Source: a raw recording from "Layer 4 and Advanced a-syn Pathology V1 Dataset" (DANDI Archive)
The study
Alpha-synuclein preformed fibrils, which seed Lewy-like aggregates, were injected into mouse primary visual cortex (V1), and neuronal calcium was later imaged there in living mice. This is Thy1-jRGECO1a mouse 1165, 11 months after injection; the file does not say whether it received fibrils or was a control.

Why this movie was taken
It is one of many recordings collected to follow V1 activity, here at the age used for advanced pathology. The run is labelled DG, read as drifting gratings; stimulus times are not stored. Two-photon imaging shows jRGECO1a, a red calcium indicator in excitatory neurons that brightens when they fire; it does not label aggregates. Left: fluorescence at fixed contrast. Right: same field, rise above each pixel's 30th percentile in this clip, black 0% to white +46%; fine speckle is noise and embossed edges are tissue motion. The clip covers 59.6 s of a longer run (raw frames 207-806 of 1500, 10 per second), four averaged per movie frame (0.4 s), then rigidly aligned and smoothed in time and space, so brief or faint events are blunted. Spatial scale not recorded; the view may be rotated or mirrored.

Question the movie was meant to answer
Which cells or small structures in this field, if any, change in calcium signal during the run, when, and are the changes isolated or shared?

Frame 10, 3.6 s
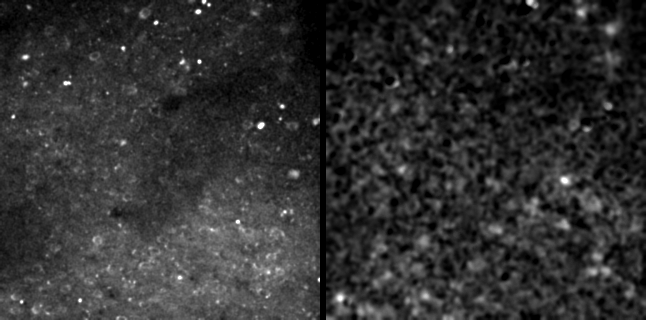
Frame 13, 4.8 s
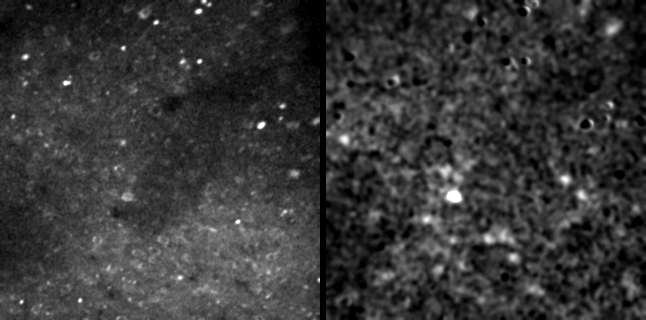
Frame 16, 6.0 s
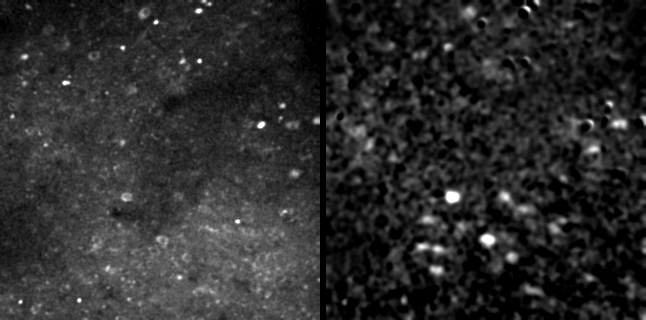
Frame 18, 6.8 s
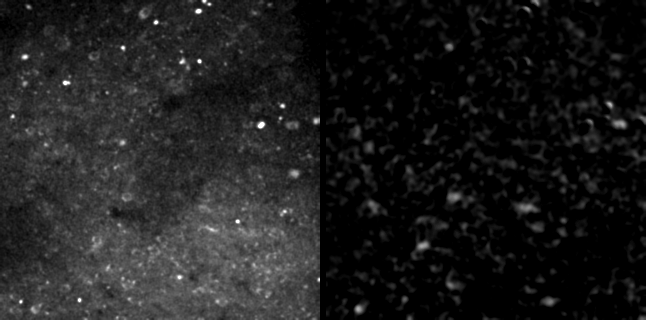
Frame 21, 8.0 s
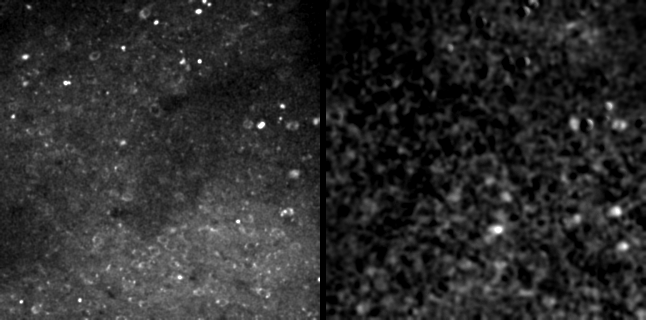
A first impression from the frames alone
The edge soma fires only in the opposite half of the 4 s cycle. The soma beside the brightest punctum brightens close to multiples of 4 s. The edge soma's listed transients (2.0, 7.2, 10.0, 38.8, 47.2, 50.4 and 54.8 s) all fall about 2.0 to 3.2 s into that cycle. The notes treat its firing as independent of shared input, but this phase preference suggests it is locked to the same clock at another phase. It could answer stimulus offset or the inter-stimulus screen, or be suppressed during the stimulus and rebound. The strongest events brighten in raw fluorescence, so focus is a poor explanation. Seven events are few, and the phase was noticed after the fact.

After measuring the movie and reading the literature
One edge neuron fires late in the cycle
In one minute of mouse visual cortex activity, a neuron at the image edge brightened seven times, always 2 to 3.2 seconds into a 4-second rhythm whose start is marked by another neuron, which suggests, but without stimulus times does not prove, that it answers a different part of the same visual stimulus.

Stimulus times are not stored, only 60 of 150 s is available, and this field has no spontaneous run. So the phase of one cell can be measured here, but not what drives it.

A ring-shaped soma at the lower-left edge brightens seven times. All 7 of 7 peaks fall 2.0-3.2 s into a 4 s cycle, while 8 of 8 detected peaks of the soma beside the brightest punctum fall at 0.0-0.4 s. Raw fluorescence of the edge soma rises 38-115% at the same phase without surround subtraction, and motion is a fraction of a pixel. It is an unreliable follower, with clear events in 7 of 15 cycles and near silence from 12 to 36 s.

Chance is unlikely but not excluded. The events give p 0.014 against uniform phase and 0.047 for shuffled intervals, and 2.66 s fits them as well as 4.04 s. On the full trace, none of 5000 surrogates with intact transients lock as well; permuting whole segments gives p 0.01. Locking weakens without the last 24 s, and the phase was noticed afterwards.

The 4 s rhythm is shared. It appears in whole-field fluorescence of the grating runs and not in the same mouse's spontaneous run. After local subtraction 30 of 135 active spots lock here and 58 of 155 in run 509, but 0 of 171 in the spontaneous run.

I first read this as a distinct opposite-phase population, 8 of 30 here and 18 of 58 in run 509. That does not stand firmly. In raw fluorescence only 5 of 8 and 9 of 18 stay away from the main group, and only 1 of 43 and 1 of 80 raw-locked spots lie far from the whole-field phase. The edge soma itself leads that whole-field phase by 1.1 s, so "opposite half" is approximate. Other mice do not support the group.

Processing could not create the seven raw events: the same averaging, smoothing and alignment yield no 4 s locking in the spontaneous run. It does limit timing to about 0.4-0.8 s, and the excerpt could exaggerate the phase preference. The dF/F baseline is not involved in the raw check; surround subtraction may create the fainter opposite spots.

The reader is right that independence from shared input should not be assumed for this cell. Offset, slow onset, later stimulus state and rebound remain open; no dip below baseline was seen. The nearest paper opened shows ON- and OFF-dominated mouse V1 neurons; what is left is one more likely example. No link to alpha-synuclein can be drawn.

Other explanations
1. Chance clustering of a spontaneous cell. For: 7 events, phase chosen afterwards, interval permutation p 0.047, segment permutation p 0.01, 8 of 15 cycles without a clear event, weaker without the last 24 s. Against: intact-transient surrogates 0 of 5000, fitted period 4.03 s. About 0.17.

2. Subtraction artefact. For the edge soma: rejected, raw peaks +38-115% at the same phase, under 0.02. For the other opposite-phase ROIs it is a serious rival: 5 of 8 (main) and 9 of 18 (509) survive in raw F relative to the main group, and 1 of 43 and 1 of 80 raw-locked ROIs relative to the field. Raw F mixes in neuropil, which pulls phases toward the field, so this test is conservative.

3. Motion or focus. For: r 0.31 with one axis. Against: tiny shifts with little 4 s power; soma-shaped rise. About 0.02.

4. Slow onset response, or preference for a later stimulus state (another direction, spatial phase, luminance decrease). Not separable from offset without stimulus times. About 0.35.

5. Suppression then rebound. No dip below baseline seen, but a near-silent cell could hide one. About 0.1.

6. Effect of alpha-synuclein. Untestable: treatment unknown, aggregates unlabelled.

Rivals 4 and 5 are conditional on locking.

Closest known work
Nearest, PMC9072422 (opened in passages): mouse V1 neurons dominated by ON or OFF responses, clustered in domains (one dataset 379 ON, 895 OFF, 307 both). Same: V1 neurons of opposite response polarity. Differs: receptive-field mapping, not a grating cycle; healthy physiology.

PMC4537103 (opened in passages): grating flashes in mouse V1 cause an early and a long-delayed response lasting about 2 s, distinguished from "the well-known OFF response". Same: a late visual response at similar delay. Differs: there early-activated cells are reactivated, while this soma has no clear early response.

PMC6181368 (opened in passages): Thy1-jRGECO1a V1 cells respond to drifting gratings, with 1 Hz modulation. Same indicator; selected for increases during the stimulus.

PMC6971207, PMC7092962, PMC6098074, opened in passages: V1 grating studies; no offset class in the passages read.

PMC8643497 (opened in passages): fibril-injected mice, somatosensory hyperactivity and synchrony; no visual phase.

PMC7237886, PMC11785254: opened by word search, no match.

Left as new: only one example in an aged Thy1-jRGECO1a mouse from a synuclein study.

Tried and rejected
- Focus or motion: rejected on raw amplitude and tiny shifts.
- Surround inversion: rejected for the edge soma only.
- Distinct opposite population: not established. After subtraction 8 of 30 and 18 of 58 locked ROIs; in raw F most locked ROIs form one mode with an early tail.
- Synchronous ensemble: correlations of the other opposite ROIs with the edge soma are only 0.08-0.59.
- Repeating stimulus sequence: no positive cycle-to-cycle correlation beyond lag 2 in 58 ROIs.
- Field-wide confinement to two windows: strong ROIs peak at all phases with an excess near 0.
- My in-cycle rotation null (0 of 5000) cuts transients; replaced by two event-preserving nulls.
- Control of the interval-permutation test: even the plainly periodic reference soma gives p 0.09, because its intervals are nearly all multiples of 4 s, so that test is weak.

